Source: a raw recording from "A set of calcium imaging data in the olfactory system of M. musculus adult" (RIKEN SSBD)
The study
The authors use in vivo two-photon GCaMP imaging in adult mice to compare activity at several levels of the olfactory system during nasal airflow (natural breathing, artificial sniffing or continuous flow) and during odors at several dilutions.

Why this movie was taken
It is one of many trials in a series pairing two odors (guaiacol, acetophenone) with periodic or continuous airflow. Here the labels indicate acetophenone 1:100 with periodic airflow, one artificial sniff per 0.6 s (inferred). The tissue is olfactory bulb, mitral/tufted cells, probably their dendrites in glomeruli (inferred); no structure is labelled. GCaMP variant not recorded. Both panels show the same 509 x 24 µm strip, 0.66 µm per displayed pixel. Top, gray: fluorescence, fixed contrast. Bottom: dF/F against the mean of 47-52 s, blurred; black no change, red +30%, yellow +80%, white +150% or more, blue -25%, cyan -50%. 207 frames, 0.106 s apart, each the mean of 3 scans, from 47.0 to 68.8 s of a 76 s recording. Stimulus times are not recorded; odor onset at about 54 s is inferred from sampled trials of the series, and its end is unknown. No motion or bleaching correction. Not chosen for its content; may be uneventful.

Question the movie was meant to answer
Does fluorescence in this strip change around the inferred odor time or with the sniff rhythm, and if so where, when and in which direction?

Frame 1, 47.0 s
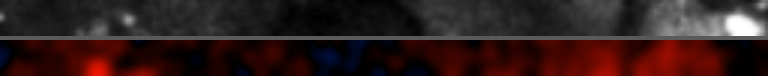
Mitral and tufted cells carry the olfactory bulb's output, and this strip probably crosses their dendritic tufts in several glomeruli. In the mouse, sensory neurons expressing the same odorant receptor converge on a glomerulus and release glutamate onto these tufts, while periglomerular and granule cells inhibit the output cells. GCaMP brightens as calcium enters active dendrites, so it reports excitation directly and inhibition only as a fall from ongoing activity. Airflow alone can drive the circuit, since many sensory neurons are mechanosensitive. The experiment therefore asks how acetophenone, expected near 54 s, changes activity already paced by a sniff every 0.6 s.

For now the tissue is in its pre-odor state, and activity is uneven. The diffuse neuropil beside the brightest compact body, perhaps a soma or thick dendrite, and across the dark gap next to it, sits modestly above its 47-52 s mean, as does a small spot near the bright puncta at the far end. The dim middle stays near baseline or slightly below. The broad elevation could be one phase of a sniff-locked or spontaneous fluctuation shared by many dendrites, but slow drift or tissue movement could produce it too. The brightest body itself is near its mean, so its brightness probably reflects indicator content or resting calcium rather than a transient.

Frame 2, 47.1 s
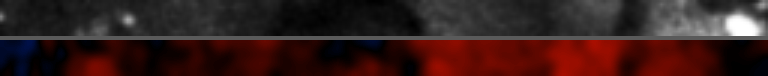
The diffuse neuropil between the dim middle and the dark gap gains calcium signal within about 0.1 s. From slightly above its mean it climbs to perhaps +15-20%, almost uniformly, and the elevation stops sharply where the dim middle begins. The neuropil beside the brightest body, already raised, does not climb with it and, if anything, eases slightly.

A fast rise shared across one patch would fit intermingled dendrites of a single glomerulus receiving common input, perhaps sensory drive from one artificial sniff, with the sharp edge marking that glomerulus's border. The unequal timing suggests that neighbouring glomeruli may sit at different phases. Tissue movement is less likely, because the puncta and bright body stay nearly in place and the gain is not paired with a loss along an edge. Still, one step cannot be told from ordinary fluctuation; a sniff-locked response should recur about every 0.6 s. Odor is not expected yet.

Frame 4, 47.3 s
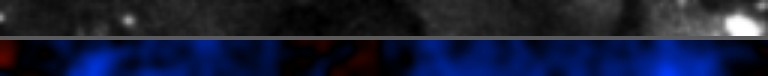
The neuropil on both sides of the dim middle loses calcium signal within about 0.2 s, swinging from above its mean to roughly 8-14% below it. The fall is staggered. The neuropil around the far puncta drops below its mean first and the patch beside the brightest body returns to about its mean, while the patch between the dim middle and the dark gap lags, still slightly raised, before it too goes under. The dim middle and the brightest body barely change.

This could be the trough of a sniff cycle: sensory drive lapses, perhaps with periglomerular inhibition, and calcium is cleared from the tufts. A fall shared across the dark gap weakens my single-glomerulus reading of the rise; it points to input common to several glomeruli, with small phase differences. The drop is quick but possible for a fast GCaMP, since GCaMP6f decays in about 150 ms in other neurons (PMC7378796). A shift in focal depth fits poorly, because the brightest body keeps its brightness within about 2% and the puncta hold position.

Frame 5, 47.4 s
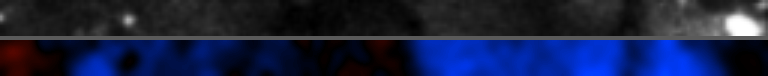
The neuropil between the dim middle and the dark gap keeps losing calcium signal, and so does the neuropil beyond the gap beside the brightest body. Both reach roughly 17-22% below their mean. Around the far puncta the fall has stopped: parts of that neuropil already edge back toward baseline, and the tissue at the extreme end sits slightly above it. The patch that fell first is thus the first to level off, which supports small phase differences between dendritic territories.

The deep loss ends at the same border with the dim middle as the earlier rise, so one population probably produced both swings. That border may simply mark where indicator-filled dendrites end. A drop this far below the mean implies that these tufts carry ongoing, probably airflow-driven, calcium that lapses between sniffs. Neither a uniform focus shift nor a tilt fits well: the two ends diverge, yet the brightest body and the sharpest far punctum both stay within about 1% of their means. If sniff-locked, the patch should rise again near 47.7 s.

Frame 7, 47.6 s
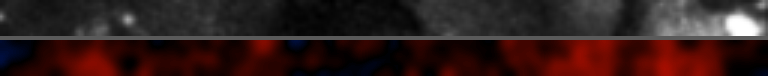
The output-cell dendrites refill with calcium, swinging within about 0.2 s from their trough to roughly 10-20% above the mean on both sides of the dim middle. Neuropil around the far puncta and beside the brightest body crosses its mean first. The patch between the dim middle and the dark gap follows, with its gap side clearly elevated while its other side barely passes baseline. That split corrects my reading of this patch as one population; it may contain tufts of two glomeruli.

High near 47.1 s, low near 47.4 s and high again now fits one 0.6 s cycle, as predicted, and probably reflects renewed airflow-driven sensory input exciting the tufts. The leaders in this rise were also early to fall, which favours consistent phase differences between territories. One cycle is thin evidence. The mouse's own breathing or pulse is an unlikely pacemaker, though, because the same strip under continuous airflow has almost no 0.6 s rhythm. The dim middle barely takes part, and the extreme end dips slightly as its neighbours rise.

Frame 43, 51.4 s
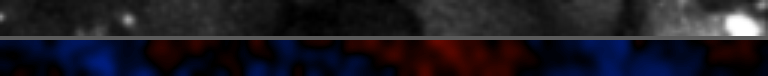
The output-cell dendrites are still in their pre-odor state, cycling between calcium filling and emptying at about the same size as at the start. The neuropil around the dark gap swings from roughly 20% below its mean to 15-20% above it and back in about 0.6 s. The troughs near 47.4 and 51.0 s fit six such periods, so the rhythm is sustained and probably paced by the artificial sniffs: under continuous airflow the same tissue shows only about 1% modulation at this period.

The order of territories also holds. Neuropil around the far puncta leads both rise and fall, the tissue flanking the dark gap follows, and the patch edge bordering the dim middle lags, still slightly raised now while its gap side is already below its mean. This supports two dendritic territories in that patch, perhaps glomeruli with different sensory latency or inhibition. Focus shifts contribute little, because the brightest body, right beside tissue that swings by almost 20%, varies by less than 1% with the rhythm. No sustained change has appeared before the expected odor.

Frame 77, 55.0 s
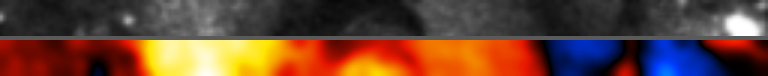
The output-cell dendrites have begun a strong, territory-specific calcium response, almost certainly to acetophenone. Neuropil between the far puncta and the dim middle ignites near 54.5 s and reaches about +150%, the ceiling of the scale, within 0.2 s. The far-end neuropil follows to about +80% but has mostly fallen by now. The patch edge bordering the dim middle passes its mean about 0.1 s later, peaks near +100% at 54.8-54.9 s and is easing. These responses dwarf the earlier rhythm, and such local differences rule out a focus shift as their main cause.

The first territory and the patch edge are each about 85-95 µm wide, near the size of a mouse glomerulus (median 78 µm, PMC12686850). Their sharp borders probably separate glomeruli whose receptors differ in odor sensitivity, with the unequal delays reflecting sensory drive and local inhibition. The gap side and the neuropil beside the brightest body keep their usual troughs of about -20% but lose their crests, rising only to about the mean or just below it. Lateral inhibition could do this, or weaker sensory drive. The opposite behavior of its halves supports two territories in that patch. The dim middle is not inert, as I had implied: a rounded part of it brightens to about +90%, revealing sparsely bright but responsive dendrites.

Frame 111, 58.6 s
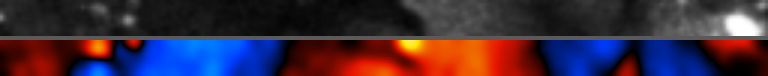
The dendritic territories now separate into burst-firing responders and suppressed tufts, so the odor response has been reshaped over 3.6 s. Neuropil between the far puncta and the dim middle, first and strongest at onset, decays from its single large transient, sinks through its mean near 56.1 s, and now stays about 20-35% below it throughout the sniff, with little rhythm left; its edge toward the dim middle lies only about 15% below. The far end still fires a calcium burst each sniff: it reaches about +130% at 58.2-58.3 s, well above its onset peak, and decays within 0.4 s. The patch edge follows 0.1 s later near +100%, and the dim middle's rounded part peaks weakly later still.

These sustained bursts suggest that acetophenone is still arriving. The silenced territory may receive its most sensitive input, now weakened by sensory-neuron adaptation or depolarization block, or by inhibition; in awake mice the most sensitive output glomeruli tend to lose response at high concentrations (PMC11908152). The tissue flanking the gap keeps its rhythm but barely regains baseline, which fits lateral inhibition or reduced sensory drive. Two small bright spots, one among the far puncta and one where the dim middle meets the patch, also flare with each sniff. They are probably individual responding dendrites or cells, because the nearest sharp punctum shifts by only a fraction of a micrometre.

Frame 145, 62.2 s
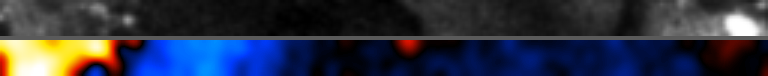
Most responding tufts switch off together near 60.5 s, about 6 s after the response began, probably because acetophenone delivery has ended. The patch edge fires its last large burst at 60.2 s, is below its mean by 60.65 s and then swings only from about -20% to its mean. The dim middle's rounded part goes quiet, and on the next cycle tissue flanking the gap again crests about 5-15% above its mean, as expected if lateral inhibition or antagonism at the receptors lifts when odor stops.

The far end is the exception. It skips the burst due near 60.66 s, resumes at 61.07 s, and still reaches about +120% every 0.6 s. These bursts run about 0.4 s behind its former schedule (equally, 0.2 s ahead), while the gap-flanking tufts hold their timing within about 0.05 s, so the sniff clock did not slip. Residual odor carried by each air pulse could drive them, perhaps later in the cycle because it is weaker; under continuous airflow the far end falls silent after odor. The neighboring territory stays about 20-35% below its mean with almost no rhythm, despite recovery elsewhere. That favors persistent sensory-neuron depolarization block or adaptation, or inhibition confined to that territory, over bulb-wide lateral inhibition.

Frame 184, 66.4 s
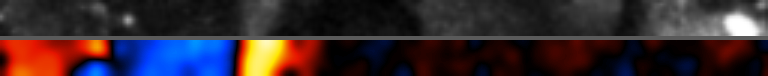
Part of the silenced territory wakes up step by step, probably as residual acetophenone thins. Its strip bordering the dim middle, still about 20% below the mean at 62.2 s, begins to pulse near 62.8 s and fires harder on each sniff: about +10% at 63.4 s, +48% at 64.6 s, +87% at 65.8 s and nearly +100% at 66.4 s, emptying almost to its mean in between. The rest stays about 25-35% below its mean with little rhythm. The sharp edge between them corrects my treatment of this territory as one unit; it probably contains tufts of two glomeruli.

The recovering strip leads the far end by about 0.1 s, as expected of highly sensitive sensory neurons escaping depolarization block or adaptation as concentration falls. Fading local inhibition could also free these tufts. Under continuous airflow the same strip also brightens after the odor, but without bursts, so the air pulses seem to set the beat and something slower permits the recovery. The far end's bursts have weakened from about +115% to +75%, supporting odor clearance, although adaptation could do this too. The gap-flanking tufts keep a near pre-odor rhythm, so the remaining odor effects are local.

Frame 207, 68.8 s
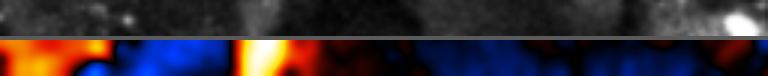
The silenced territory is now escaping in stages: its border strip fires harder, and the rest has regained a weak sniff rhythm. The strip's dendrites reach about +130-140% at 68.2 s and again at 68.8 s. Between bursts they fall to about +10-25%, slightly higher than before, so calcium is close to cleared before each sniff. The remaining neuropil has begun to rise a little more with each sniff, and climbs from about -25% nearly to its mean at 68.3-68.4 s before sinking back by 68.6 s.

That rise comes as the gap-flanking tufts empty and just after the far end peaks near +65%. It therefore follows the far end's present timing, not this neuropil's own pre-odor timing, and probably reflects residual acetophenone driving sensory neurons as depolarization block, adaptation or local inhibition lifts. Scattered out-of-focus light could contribute, but the rise is nearly even across the territory rather than strongest beside the strip.

The far end's bursts ease only slightly further, from about +70% to +65%, so they give weak evidence of continuing odor clearance. Gap-flanking tufts still cycle from about -25% to +12%, leaving lasting odor effects confined to particular territories.

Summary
Sensory neurons drive the dendrites of mitral and tufted cells, probably gathered here in several glomeruli, while interneurons restrain them. From 47 to about 54 s, calcium in the most rhythmic dendrites rose and fell by roughly 20% every 0.6 s, with small, fairly consistent lags between territories, paced by airflow: the rhythm is nearly absent in the same strip under continuous airflow. Near 54.5 s the territories diverged. The one between the far puncta and the dim middle reached about +150% within 0.2 s, sank through its mean near 56.1 s and by 58.6 s sat 20-35% below it. The far end burst on every cycle, strengthening to about +130%. The patch edge beside the dim middle also burst, while tufts flanking the dark gap lost their crests. Near 60.5 s, about 6 s after onset, the patch edge stopped and the gap-flanking tufts recovered almost at once, probably marking the end of odor. The far end skipped one burst, resumed on a shifted schedule near +120%, and weakened to about +65%. From about 62.8 s a strip of the silenced territory fired harder on each cycle, reaching +130-140% by 68.8 s. Adaptation, depolarization block or local inhibition could explain the silence.

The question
Yes, fluorescence changes both with the sniff period and around the inferred odor time. The movie shows this clearly; it only partly answers why. Frames at 47.0-47.6 and 51.4 s show the modest baseline rhythm, widest in tufts flanking the gap. A strong onset comes near 54.5 s and an abrupt partial offset near 60.5 s, both repeated within about 0.3 s in a second trial. Increases dominate at the far end, the patch edge and, late, the border strip; decreases dominate in the silenced territory and, more weakly and only until 60.5 s, around the gap. Guaiacol drives a different set, with the dim middle strongest and the patch edge unexcited, so the pattern is odor-specific. Without stimulus times or an odor-free trial, exact odor timing is still inferred. Movement adds little here: the brightest body varies by less than 1% with the pre-odor rhythm.

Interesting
1. The earliest, strongest responder fell silent, and its border strip later woke before the rest. This could be sensory depolarization block or adaptation released as odor thins, or inhibition that most reduces sensitive glomeruli at high concentration (PMC11908152), in two glomeruli of different sensitivity. The sequence is well supported and repeats in a second trial; the mechanism is a guess. Image sensory-neuron terminals across dilutions, with and without GABA receptor blockers.

2. The far end missed its expected burst near 60.66 s and resumed 1.0 s after the previous one. Its bursts then stayed about 0.4 s behind (or 0.2 s ahead of) their earlier schedule, although the gap-flanking rhythm did not slip. The repeat trial shows the same skip and shift, so a disturbed sniff or the mouse's own breathing is unlikely. Under continuous airflow no bursts follow the odor, which suggests that air pulses carry residual odor to sensitive sensory neurons. Record airflow and odor concentration in the nose together, and vary pulse timing after the valve closes.

3. The tufts flanking the gap lost calcium while others burst, then recovered on the cycle after the bursts stopped. Lateral inhibition is plausible but with only low to moderate confidence: the dip slightly exceeds earlier troughs, and in other mice suppressed output cells nearly always showed less glutamate input too (PMC8059884). Image glutamate release there first, then silence periglomerular or short-axon cells.

